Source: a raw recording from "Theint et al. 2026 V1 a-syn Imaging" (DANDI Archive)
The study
Lewy body dementias involve alpha-synuclein aggregates in cortical neurons and impaired visual perception. The authors injected primary visual cortex (V1) of Thy1-jRGECO1a mice with alpha-synuclein pre-formed fibrils, which seed aggregates, or a control solution, and imaged the awake mice through a cranial window over the following months.

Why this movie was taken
It is one of many recordings made to follow spontaneous and visually evoked activity; nobody chose it for what it shows. Awake, head-fixed mouse 600, upper layers of V1, 1 month after injection, in front of a black screen with no visual stimulus. The file does not say which injection it got. jRGECO1a is a red calcium indicator that brightens in neurons and their processes when they fire; it does not report aggregates. Left: fluorescence, fixed contrast. Right: same field, rise above each pixel's 30th percentile in this clip, 0% (black) to +98% (white), smoothed; faint flickering grain is photon noise. The clip is a 59.6 s excerpt, 150 frames, 0.4 s apart, each averaging 4 raw frames, so fast events are blurred. Aligned in plane; motion in depth remains; bleaching not corrected. Pixels 1.1 µm; the view may be rotated or mirrored.

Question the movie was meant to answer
Which neurons and processes are spontaneously active without visual stimulation, how often, and are they active singly or together?

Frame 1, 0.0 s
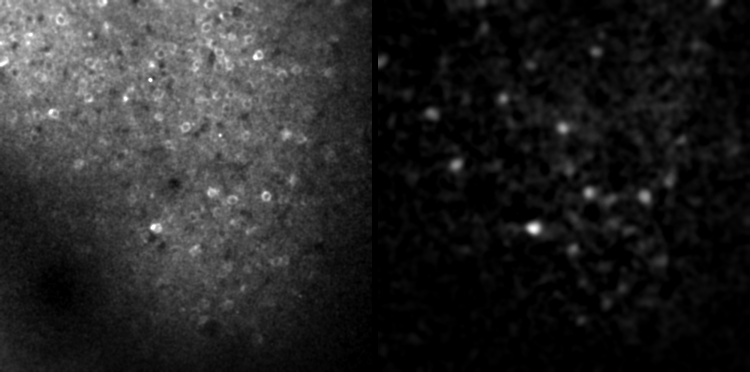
Upper-layer neurons of V1 in an awake mouse are being read out through their calcium. When a Thy1-jRGECO1a neuron fires, voltage-gated channels admit calcium, the indicator brightens within tens of milliseconds, and it fades fast as calcium is pumped out: the signal halves in about 0.11 to 0.18 s in Thy1-jRGECO1a lines [PMC6181368]. A soma's brightness therefore reports spiking in the last few tenths of a second. Many cell bodies appear as rings because the indicator carries a nuclear export signal and fills the cytoplasm but not the nucleus; the haze between them is neuropil, the mesh of dendrites and axons. Dark gaps are probably vessels or unlabelled cells, and the large shadow is probably an overlying vessel or poor optical access, so silence there means little.

With only a black screen, firing must come from recurrent cortical input, thalamic drive and brain state such as arousal or running. The recording asks who fires, how often and whether together; it cannot show aggregates, and the injection is unknown.

The network is already active but sparse: roughly ten scattered somata stand above their own baselines, one strongly, while most visible neurons stay near rest and the neuropil is only slightly raised. Their onsets precede the clip, so shared timing cannot yet be judged.

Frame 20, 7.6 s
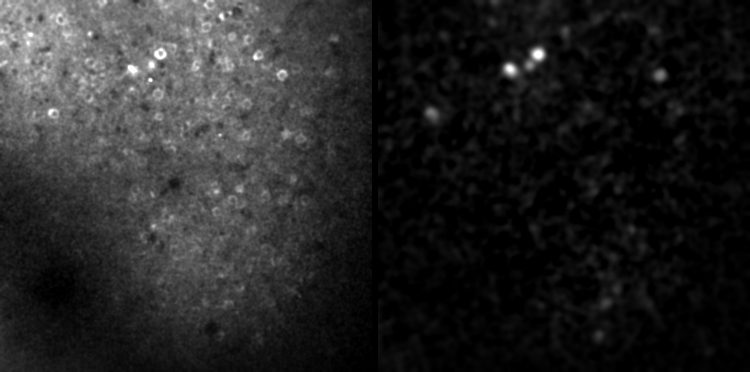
Individual V1 neurons take turns firing, so activity stays sparse while its membership changes. The strongly active soma at the start is back near baseline by 1.2 s, and most of that first group has faded by 2.4 s, when almost nothing is clearly raised. Such a quick fall fits calcium clearance after brief bursts.

At 3.2 s the neuropil brightens across the tissue for a single frame although only a few somata are clearly raised. This is probably a brief wave of shared input reaching many dendrites and axons, with few neurons driven to burst. A weaker rise at 6.4 s is confined to the better-lit tissue and has settled by 7.6 s.

Different small sets of somata light up at 4.0, 5.2 and 6.4 s. Some neurons return: one of the two bright neighbours now was also active at 1.2 and 5.2 s, and a soma nearer the edge was active at 0 s. The two neighbours are bright together now, but only one stood out at 5.2 s, so they are not locked together; chance overlap or some shared input could both explain this.

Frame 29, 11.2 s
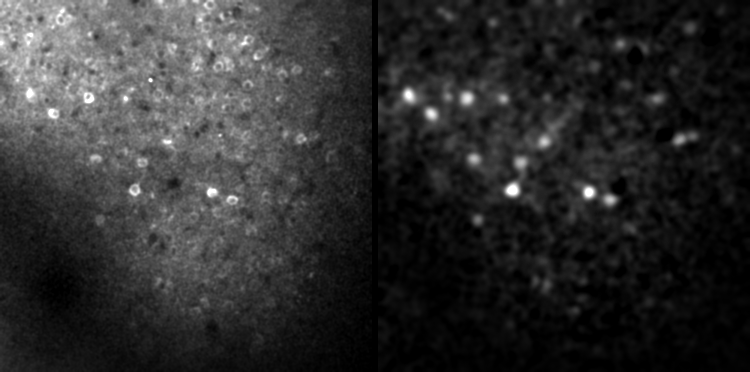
V1 alternates between near silence and group firing here. The two neighbours that were bright at 7.6 s drop to about a quarter of their response by 8.0 s, while the weakly raised soma between them peaks, so these three cells were not active in step. That quick fall fits this indicator, whose signal halves in under 0.2 s in these mice [PMC6181368]. Activity then falls to a few weak somata at 8.8 s, recovers modestly in a scattered set at 9.6 s and almost stops at 10.4 s.

By 11.2 s about a dozen somata are raised together, with the neuropil up by about a tenth, the broadest event so far. Recruitment is staggered: one of the brightest cells, a neighbour a little way off and a few others were already raised at 10.8 s, and the rest joined within 0.4 s. Shared recurrent input or a shift in arousal could recruit them; spike order within a frame is hidden. The edge soma, active at 0, 7.6 and 8.0 s, joins again.

The soma at 8.0 s and one at 11.2 s each have a faint streak pointing the same way, probably obliquely cut apical dendrites. Bright puncta and steady ring-shaped somata stay in place and nearly unchanged, so movement in depth is unlikely to have made this event.

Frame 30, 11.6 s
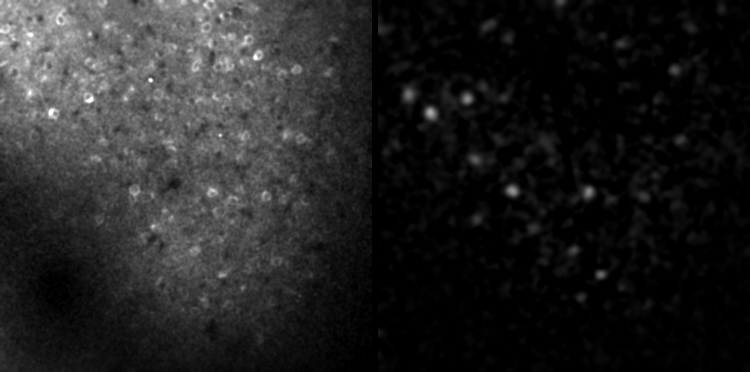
The group event is brief: the V1 neurons recruited at 11.2 s are already clearing calcium by 11.6 s. About half a dozen remain clearly raised but dimmer, the brightest at roughly half their peak, as expected after a short burst. One of the group nearest the edge dims least, perhaps because it is still spiking. The neuropil rise has also gone, so the shared drive ended within a frame or so.

Several weaker participants, including the soma with the streak, fall almost to baseline together. With a signal that halves in under 0.2 s, a short burst leaves little after 0.4 s, so this needs no movement of the tissue. The fixed puncta and steady rings look the same before, during and after the event. The dozen cells of 11.2 s therefore probably all fired within a few tenths of a second of each other, although that does not show what drove them.

A few weak somata elsewhere appear now, probably new, unrelated firing.

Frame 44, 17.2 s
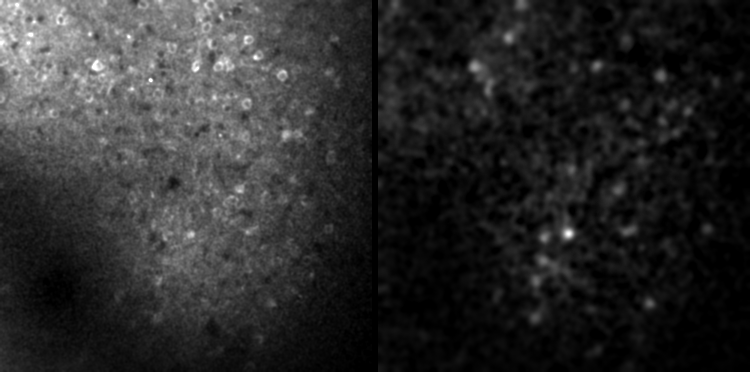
Firing in V1 passes between small, changing sets of neurons. The survivors of the 11.2 s event are near baseline by 12.4 s, when only a few somata elsewhere are raised. A separate handful fires at 13.6 s, and one soma, moderately raised then, peaks very strongly at 14.0 s and is still bright at 14.4 s.

At 14.8 s another neuron starts to climb. It gives a very strong response at 15.2 and 15.6 s and falls to a weak residue by 16.4 s. Calcium clears too quickly for one brief burst, so it probably fired repeatedly for about a second. Its close neighbour had peaked earlier, at 13.6 s, and is moderately raised again around 16.0 s, so the two overlap without being locked together. Faint patches around the bursting soma could be its dendrites or local neuropil. A peripheral soma raised at 12.4 s reappears at 16.4 s, so some cells do recur.

By 17.2 s about ten somata are raised, most of them weakly, one bright spot with a short streak that is probably a dendrite. The neuropil rises across the tissue in the same frame, so this resembles a weaker version of the 11.2 s event, probably reflecting shared input.

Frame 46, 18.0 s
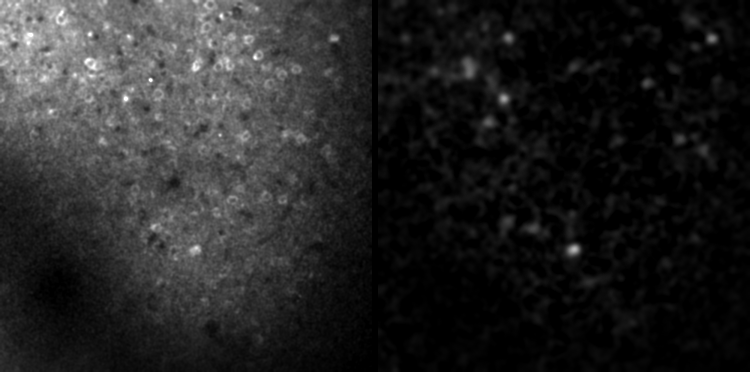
V1 returns to firing in small, changing sets as the neuropil rise of 17.2 s dies away. At 17.6 s two widely separated neurons brighten strongly while the brightest cell of 17.2 s fades. One sends up a thin streak, probably its apical dendrite, and falls to less than half its response by 18.0 s. The other, toward the dim margin of the labelled tissue, also halves. Both falls fit calcium clearance after a short burst, with the signal halving in a fraction of the frame interval. Their coincidence in one frame allows shared drive but cannot show it.

By 18.0 s several other cells are raised, including two nearby somata and a bright one close to the 17.2 s cell. The compact 17.2 s spot may have been the dendrite of the soma seen now, since a faint streak from it points there; if so, the process brightened before its cell body, but two separate cells are equally possible.

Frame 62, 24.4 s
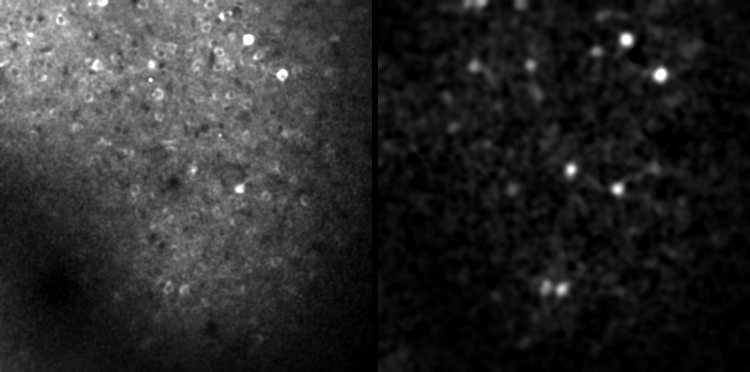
V1 firing moves among changing sets, broadens briefly at 20.0 s, then gathers into another group event. Near the periphery the soma that fired at 17.6 s falls almost to baseline by 18.4 s, rises again from 19.2 s, peaks at 19.6 s and stays bright until 20.8 s. Calcium clears too quickly for one burst, so it probably kept spiking for well over a second. At 20.0 s about ten other somata are raised, most of them weakly. One of them brightens again at 23.2 s but not between, and edge neurons flare at 22.0 and 22.4 s while little else is active.

At 24.4 s about ten somata are raised, at least four strongly. One of the strongest also fired at 21.2 s and was near baseline by 22.4 s, so it produced two separate bursts about 3 s apart. Another was already rising at 24.0 s, so onsets are staggered. One active cell has a thin process, probably a dendrite, and two adjacent somata near the dim margin rise together.

The neuropil rises in the same frame while steady rings and puncta hold, which favours real recruitment by shared input. Arousal could supply it, but nothing here reports the mouse's state.

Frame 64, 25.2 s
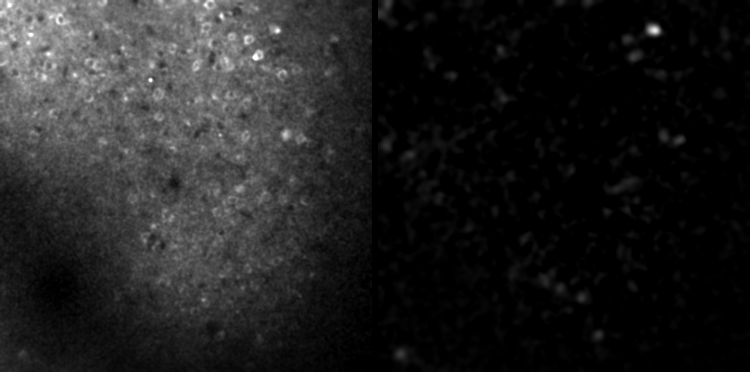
The second strong group event ends as quickly as the first, and V1 returns to near silence within 0.8 s. Two of the strongest neurons keep roughly 70 to 80% of their response at 24.8 s and are near baseline by 25.2 s, while remaining visible as ring-shaped somata. They probably fired on a little past 24.4 s, since a single burst would have faded more by the next frame, and then cleared calcium.

The adjacent pair separates: one member is nearly quiet at 24.8 s, while the other keeps most of its signal and fades by 25.2 s, so they joined the event together but stopped at different times. The neuron with the thin process loses its compact signal almost at once, as after a short burst, leaving a faint elongated patch that is perhaps its dendrite. The neuropil falls too, as after 11.2 s.

One soma does the opposite: near rest at 24.4 s, it rises at 24.8 s and brightens further by 25.2 s as its neighbours fade. It probably fired after the group.

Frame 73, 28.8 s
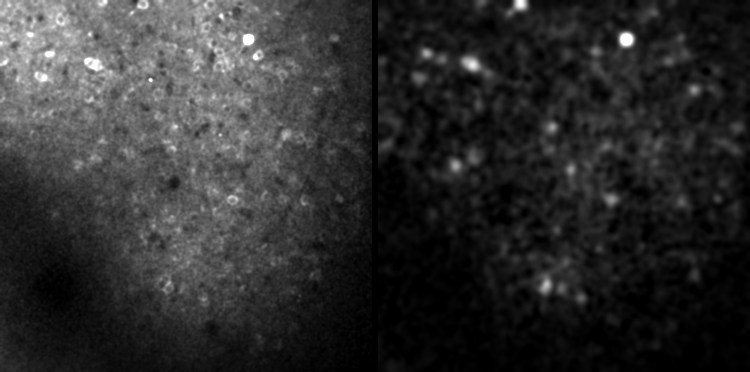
V1 drops to near silence at 25.6 s, fires cell by cell, then produces the broadest group event so far by 28.8 s. The neuron still rising at 25.2 s loses about two thirds of its signal in 0.4 s, as expected when a neuron stops firing and an indicator this fast clears.

At 26.4 s one neuron responds strongly while few others are raised. By 27.2 s it is near baseline but visible as a ring. Another neuron is then bright, dims by 27.6 s as a third rises, and activity almost stops at 28.0 s.

By 28.8 s about fourteen somata are raised, and the neuropil rise rivals that of 11.2 s. The event builds over two frames: the brightest soma and one of a pair in the better-lit tissue had begun to rise at 28.4 s. The two adjacent somata near the dim margin that fired together at 24.4 s are raised again, so this pair may share input. Steady rings and puncta elsewhere are unchanged, so real recruitment is the better explanation than movement in depth. A wave of recurrent or arousal-related input could cause it, but that remains a guess.

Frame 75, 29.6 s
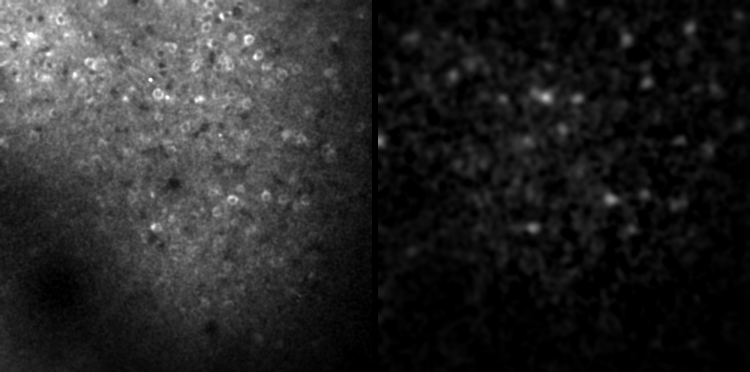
The group event breaks up within 0.8 s, and its members fade at different rates. The strongest neuron is as bright at 29.2 s as at 28.8 s, then falls by about half by 29.6 s, so it probably fired on for several tenths of a second before clearing calcium. The bright pair in the better-lit tissue has dimmed sharply by 29.2 s, with both rings still there, as expected after a short burst. One soma holds a moderate rise throughout, so it probably kept spiking as the others stopped.

The group farther toward the dim margin fades almost at once, so the number of clearly raised somata drops from about fourteen to four in a single frame. The neuropil declines more slowly and is still above its usual level at 29.6 s, so background input probably outlasts the somatic firing.

A few compact spots lying roughly in a row are weak at 29.2 s and brighter by 29.6 s, as a separate soma also stands out. They are probably newly active neurons or processes.

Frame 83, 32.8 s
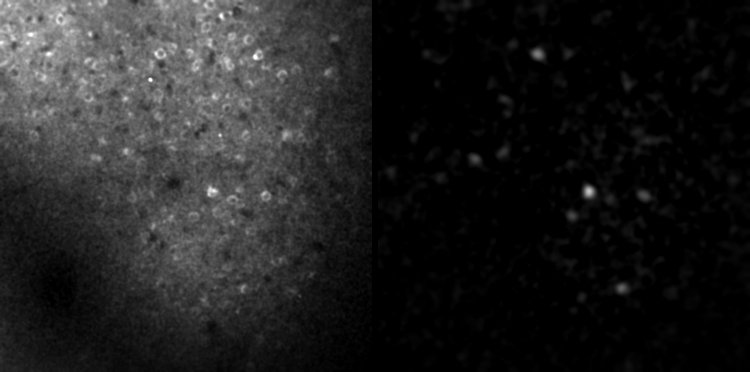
V1 produces another group event almost at once, then returns to cell-by-cell firing. At 30.0 s the row of spots has largely faded, an edge neuron flares and several weaker cells rise. By 30.4 s about eleven somata are raised across the tissue, with the neuropil nearly as bright as at 28.8 s. By 30.8 s only about three remain, so this event is as brief as the others and follows the last by only 1.6 s. One participant falls quiet and is active again at 32.4 s, so it fired two separate bursts.

One compact signal builds at 30.4 s, peaks at 30.8 s and about halves by 31.2 s. Another peaks nearby at 31.6 s and is gone by 32.4 s; with no clear ring, it could be a dendrite. Two neighbouring somata near the periphery take turns, one raised at 30.8 and 31.2 s, the other at 31.6 s. A soma beside the shadow is bright at 31.2 and 31.6 s, drops by 32.0 s and rises weakly again by 32.8 s.

By 32.8 s one neuron stands out as the neuropil drops below its usual level. It is one of the brightest cells of the 11.2 s event, now firing with little else active.

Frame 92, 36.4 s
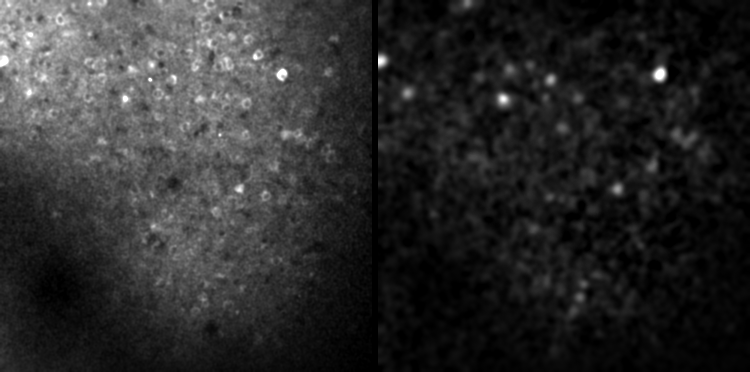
V1 fires cell by cell again, then begins a modest group event. Activity almost stops at 33.6 s, and by 34.4 s about five scattered somata are raised. One of them climbs to a strong response at 35.2 s while most others stay weak, so it probably fired repeatedly. By 36.0 s it is near baseline but still faintly visible as a ring, as expected when calcium clears.

By 36.4 s several somata are raised and the neuropil is clearly brighter across the tissue, so the event shows more in the mesh of processes than in cell bodies. The strongest soma was already rising at 36.0 s. It is the same neuron that burst at 21.2 and 24.4 s, so some cells are much more active than their neighbours. Two close neighbours swap places between those frames, one dimming as the other brightens, so they are not locked together.

The same pair and an edge soma were also weakly raised at 34.0 s, again with some neuropil haze. Shared input or arousal could recruit them on both occasions, but two coincidences prove little.

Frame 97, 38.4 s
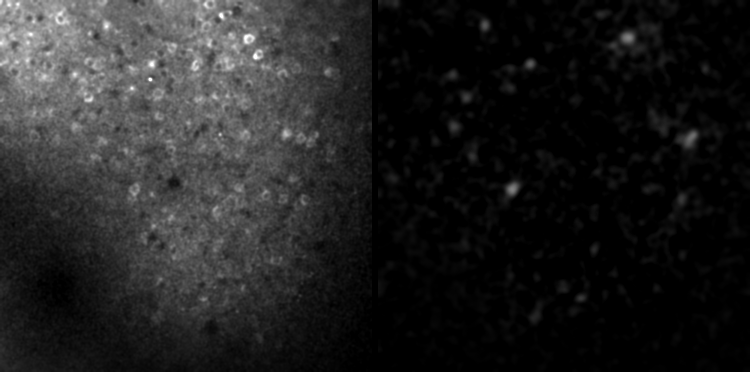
The group event continues with changed members, then gives way to staggered firing in V1. The strongest neuron of 36.4 s falls sharply by 36.8 s, is moderately raised at 37.2 s and remains visible as a ring, so it cleared calcium and probably fired again weakly. The edge soma stays bright until 36.8 s, then drops out. At 36.8 s about ten somata are clearly raised, more than at 36.4 s, and the neuropil is just as bright. They include two adjacent somata and the lower pair near the dim margin that was also raised at 24.4 and 28.8 s, here with a faint streak that is perhaps a dendrite. Most of this set fades by 37.2 s.

At 38.0 s two well-separated neurons respond strongly. One belonged to the adjacent pair of 36.8 s; it had fallen quiet and now fires again without its partner, so those two are not locked together. The other was a member of the 11.2 s event and was faintly raised at 37.6 s. Both dim by 38.4 s, the second more slowly, perhaps because it fired longer.

By 38.4 s the neuropil nears baseline and a few other somata are raised, so local firing continues without a general rise.

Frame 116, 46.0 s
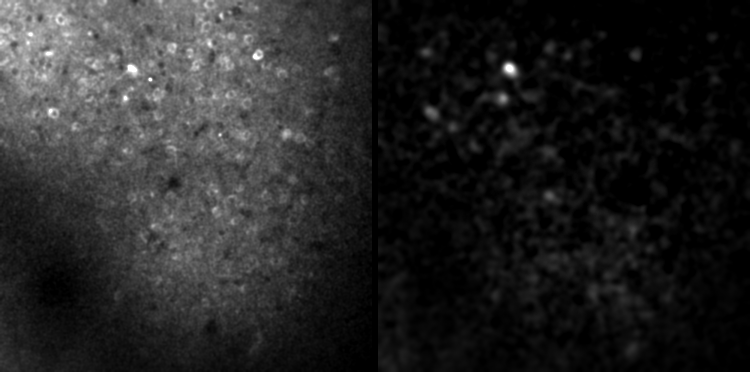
V1 almost falls silent, then activity returns as small groups of neighbouring neurons that mostly swap members. One peripheral soma stands out at 39.6 s, another neuron flares strongly at 40.4 s, and by 40.8 s no cell is clearly raised. About ten somata then rise together by 42.0 s with brighter neuropil, two of them very strongly, and most have faded by 42.4 s.

At 42.4 s an adjacent pair is active. A third cell beside them joins strongly at 42.8 s as the pair begins to fade; by 43.6 s one of the pair is much dimmer, the other is gone and the third is at about half its peak. Being close therefore still does not lock cells together.

Two somata in the better-lit tissue are weakly raised together at 43.6 s and more strongly at 46.0 s, but one of them stays raised alone at 44.0 and 44.4 s. Shared input is plausible, though two coincidences prove little.

At 46.0 s another neuron responds very strongly, probably in a burst. Faint haze spreads through the more shaded tissue for that frame only; steady rings and puncta hold elsewhere, so a brief diffuse signal is likelier than movement in depth.

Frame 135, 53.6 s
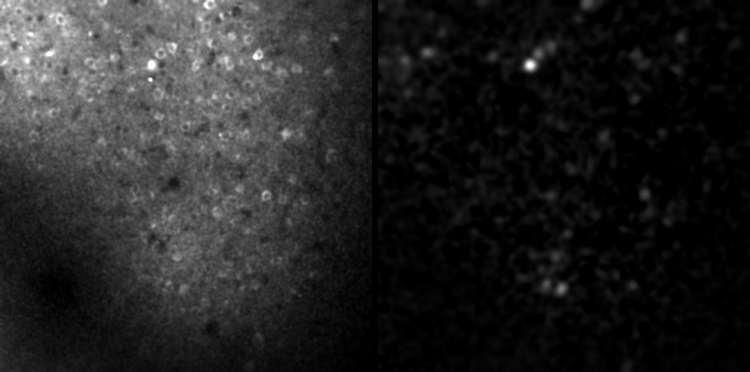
V1 alternates between near silence and small group firing, and several neurons recur in new company. The burst neuron of 46.0 s is at baseline by 47.2 s, when only a few weak spots remain. About ten scattered cells rise at 48.0 s and half of them have faded by 48.4 s.

At 49.2 s one neuron gives an exceptionally strong response; it is still bright at 49.6 s as a second joins it, and is a clear ring at 51.2 s after its signal has fallen, so it fired and then cleared calcium. A different neuron dominates at 50.4 s. Near silence at 51.6 s is followed at 52.4 s by several strong somata across the tissue, most of them quiet by 53.6 s.

Two better-lit somata fire together at 49.2 and 52.4 s, but one is active alone at 50.4 and 50.8 s. They may share some input, yet they are not locked together, and chance could produce this much overlap.

At 53.6 s a soma that had already burst several times, as at 8.0 and 38.0 s, fires strongly beside two weakly raised neighbours. The close pair near the dim margin also rises together again.

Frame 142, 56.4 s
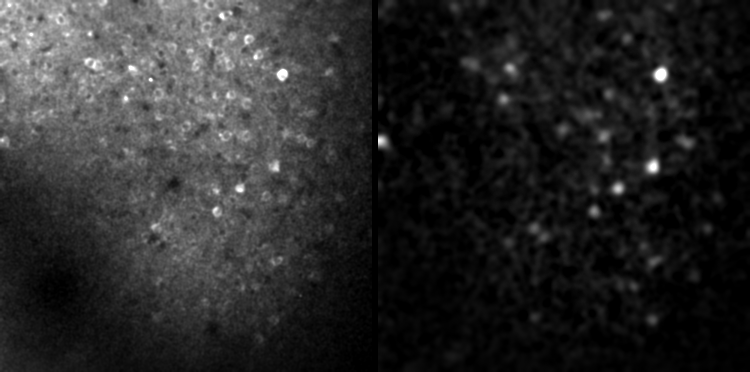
Three nearby V1 neurons become active together, but their firing starts at different times and spreads over about two seconds. The burst neuron of 53.6 s is much dimmer by 54.0 s and gone by 54.4 s. One soma then climbs from 54.0 s to a very strong response at 55.2 and 55.6 s. Calcium clears too quickly for one brief burst, so it probably fired repeatedly.

Its neighbour follows: it rises at 54.4 s, peaks at 54.8 s, sinks by more than half by 55.6 s and then brightens sharply again at 56.0 s, when a third cell in the row joins it from near baseline. A faint process from the third cell, probably a dendrite, points back toward the others. Shared input could recruit them; one exciting the next is only a guess.

By 56.4 s the first soma has dimmed by half but remains visible as a ring, supporting real firing and clearance. A more distant neuron, already a bright ring at 56.0 s, now peaks; it is the one that burst at 21.2, 24.4 and 36.4 s. About ten somata are raised in all and the neuropil rises, so the row's activity ends inside a broader group event.

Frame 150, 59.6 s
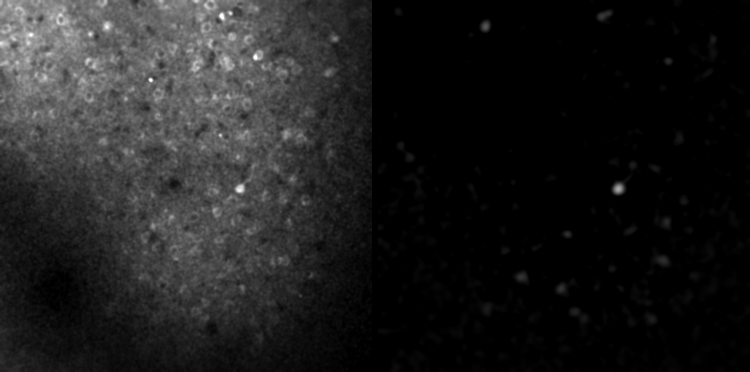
The row of V1 neurons fires again, but its members soon separate. The distant neuron that peaked at 56.4 s is much dimmer by 56.8 s yet still a ring, so it fired and then cleared calcium. The row's first two cells also drop to near baseline in that 0.4 s, about the rate expected for an indicator whose signal halves in under 0.2 s.

Both rise weakly at 57.6 s and clearly at 58.0 s. The first stays bright at 58.4 s as its neighbour fades; the neighbour then bursts strongly at 58.8 s, dims by 59.2 s and is again the strongest active cell at 59.6 s, with the first quiet but still ring-shaped. They probably share some input, yet fire independently of each other at times. The third cell does not rejoin. A thin process now leaves the neighbour, probably a dendrite.

The neuropil ends at its lowest level of the clip, so this soma's activity needs no general rise. Across the clip, firing was mostly sparse and staggered, with a clearly raised minority of about four somata at a typical moment and brief group events of about ten to fourteen.

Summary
V1 neurons admit calcium when they spike. jRGECO1a brightens in the soma and sometimes a dendrite, then dims as calcium is cleared, halving in about 0.11 to 0.18 s in Thy1-jRGECO1a lines [PMC6181368]. With no visual stimulus, firing must come from recurrent cortical input, thalamic drive and brain state.

Most visible neurons stayed near rest while small, changing sets fired. About ten somata were raised at 0 s, and near silence returned at 10.4, 25.6, 28.0, 33.6, 40.8 and 51.6 s. Brief group events of about ten to fourteen somata came at 11.2, 24.4, 28.8, 30.4, 36.8, 42.0, 48.0 and 56.4 s, with weaker ones at 17.2 and 20.0 s. Most broke up within about a second. The larger ones usually came with brighter neuropil, as shared input would give, and the neuropil also rose at 3.2 s with few somata active. Fixed puncta and steady rings changed little throughout, so movement in depth explains little of this; a small contribution cannot be excluded. Late on, three neighbouring neurons in a row fired in overlapping bursts (54.0 to 56.4 s). Two of them were active again from 57.6 s, and one was still bright at 59.6 s.

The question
The movie answers it in large part. Which: scattered somata across the accessible tissue, typically about four and at most about fourteen raised by over 30% at once, plus a few probable dendrites (17.6, 56.0, 59.6 s). How often: of about 150 somata that could be followed, chosen because they brightened at some point, the typical one crossed that level twice in the minute, about a quarter never did, and the busiest did so more than ten times. Singly or together: both. Staggered firing dominates, but the number active varied more from frame to frame than if the cells fired independently, so there is real though modest synchrony; no single group event was larger than chance alone could produce. At 0.4 s sampling spike order is hidden, and cells under the shadow cannot be judged. Injection effects cannot be inferred.

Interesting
1. Two adjacent somata near the dim margin were raised together at 24.4, 28.8, 36.8, 50.8 and 53.6 s, with few solo events, and their signals correlate (r about 0.43) beyond any time-shifted comparison. They may share input. Confidence is moderate, since cells so close can contaminate each other's signal. Test: correlate their traces over the full session with tighter outlines, and record pupil and running.

2. Neurons in a row were active at overlapping but offset times from 54.0 s. The first two separated again by 59.6 s, and earlier in the clip each often fired alone. This could be a small, loosely coupled ensemble. I am fairly sure of the staggering, unsure of any connection. Test: look for recurrence at faster sampling, then stimulate one cell optically.

3. One ring-shaped soma carries a compact bright spot on one side at 0, 28.8, 38.4 and 59.6 s, with little rise above baseline. It could be indicator held in lysosomes, where jRGECO1a collects as bright, less responsive puncta [PMC4846379], also in Thy1 lines [PMC6181368], or lipofuscin; it is not evidence of an aggregate. Confidence is low. Test: check emission spectra, then stain for lysosomes and phosphorylated alpha-synuclein.

